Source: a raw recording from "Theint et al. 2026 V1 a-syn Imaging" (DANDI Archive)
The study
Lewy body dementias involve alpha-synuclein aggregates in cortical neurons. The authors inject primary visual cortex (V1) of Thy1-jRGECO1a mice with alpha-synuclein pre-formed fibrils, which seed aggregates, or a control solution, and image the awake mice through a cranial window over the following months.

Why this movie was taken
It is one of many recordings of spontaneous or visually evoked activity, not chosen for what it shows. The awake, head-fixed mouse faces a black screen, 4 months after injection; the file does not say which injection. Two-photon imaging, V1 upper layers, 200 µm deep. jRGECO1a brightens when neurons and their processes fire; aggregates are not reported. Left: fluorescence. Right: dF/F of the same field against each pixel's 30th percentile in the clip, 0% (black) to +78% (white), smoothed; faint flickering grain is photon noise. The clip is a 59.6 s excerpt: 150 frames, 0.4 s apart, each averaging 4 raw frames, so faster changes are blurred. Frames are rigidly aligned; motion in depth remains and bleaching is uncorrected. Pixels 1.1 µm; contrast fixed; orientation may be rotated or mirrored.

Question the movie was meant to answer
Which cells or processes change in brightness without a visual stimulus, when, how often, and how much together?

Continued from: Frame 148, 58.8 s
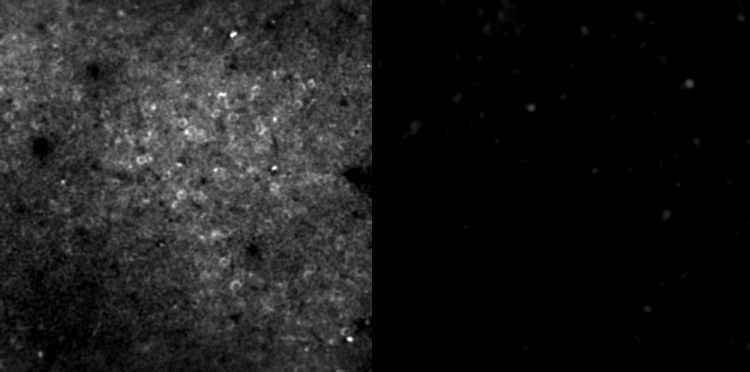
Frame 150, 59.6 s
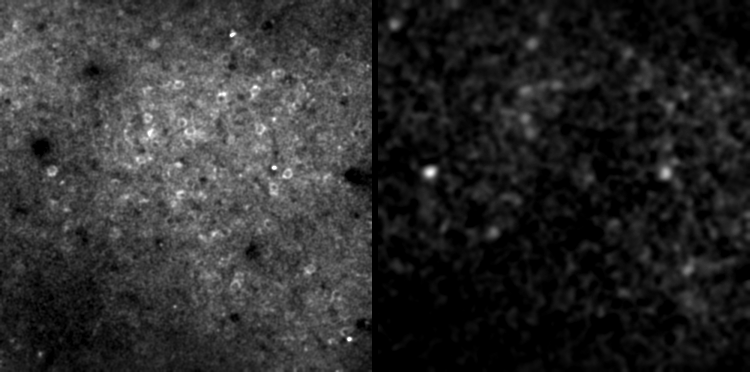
The network leaves its trough as it has before, with one active pyramidal neuron first and then other cells as the neuropil returns. At 59.2 s the lower-right soma that was active from 56.8 to 58.0 s brightens again amid weak, mostly local neuropil signal. By 59.6 s it has lost part of its dF/F with its ring still visible, while neuropil is weakly raised over much of the field, strongest in the upper half. Its decline against the general rise fits a brief renewed burst followed by calcium clearance.

Two widely separated somata now stand out, one below the left vessel and one beside the bright-ringed soma right of centre. The second burst with that soma at 47.2 s, so it too fires repeatedly. Shared input could recruit both; their rings become clear only as they brighten.

Over the minute, firing looks sparse, brief and rotating, yet not independent. More somata are active when neuropil is high, and very few in the troughs, which points to shared input or arousal setting when cells may fire while the identity of the active cells keeps changing. Neither arousal nor movement was recorded, so that source remains a guess.

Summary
Pyramidal neurons in upper V1 fire sparsely with no visual stimulus, and the active set changes within seconds. Spikes admit calcium, which brightens jRGECO1a; clearance then dims it, with half-decay times under 0.2 s in these mice (PMC6181368). Input probably comes from recurrent cortex and arousal or movement, neither of which was measured. Activity is low at 0.0 s; scattered bursts follow from 2.8 s. Strong single-cell bursts include one neuron beside a vessel at 5.2 and 15.2 s, an upper-right cell at 17.2 and 32.4 s, one against the right-hand vessel at 25.6 and 40.8 s, and the bright-ringed soma right of centre at 15.2, 46.8–48.0 and 56.8 s. The largest groups, about eleven somata, come at 32.0 and 46.8 s. Neuropil, the summed dendritic and axonal signal, rises and falls across the field within one or two 0.4 s steps. Deep troughs come at 10.0, 17.6, 38.4, 52.0, 55.2 and 58.8 s, with field brightness 10–13% below its mean. Capillaries and compact spots keep their contrast in them, so they are probably pauses in shared input, not tissue moving in depth.

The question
Scattered somata and neuropil change without a stimulus. Most somatic events, about 80%, last 0.4–0.8 s, and at a typical moment about four cells are clearly raised. Many cells repeat: the lower-right neuron fires at 4.8, 13.6, 22.0, 56.8–58.0 and 59.2 s, and the bright-ringed soma in about eight episodes. Timing is partly shared. Somata cluster more than cells firing at unrelated times would, and their number follows the neuropil (correlation about 0.6): about 1.3 active somata when neuropil is in its lowest fifth against 5.5 in its highest. Background light from neuropil does not explain this, because it survives subtraction of each cell's surroundings. Small movements cannot be excluded for single cells, and spike counts cannot be read from one dF/F value. Nothing here links activity to alpha-synuclein.

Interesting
1. Neuropil and somata rise together on average but separate at times: neuropil is raised at 30.8, 36.8 and 42.4 s with few somata, while a soma is strong over near-silent neuropil at 38.0 s. Broad subthreshold input may reach many processes while few cells spike, and layer 5 apical dendrites or incoming axons may add to the neuropil. Moderate confidence; test with pupil and running records and with separately labelled axons.

2. A few compact spots stay very bright in every frame and do not follow the field-wide swings. jRGECO1a accumulates in lysosomes in neurons elsewhere (PMC4846379, PMC6181368), so they are probably stored indicator; lipofuscin remains possible. Test with spectral imaging and later lysosome staining, with phospho-synuclein staining to check for any overlap.

3. The lower-right neuron stays near the top of the scale from 56.8 to 58.0 s as neuropil dips and recovers, several times longer than the indicator's decay, then fires again at 59.2 s. Sustained spiking partly independent of local input is likely. Moderate confidence; test with faster imaging or targeted electrophysiology.

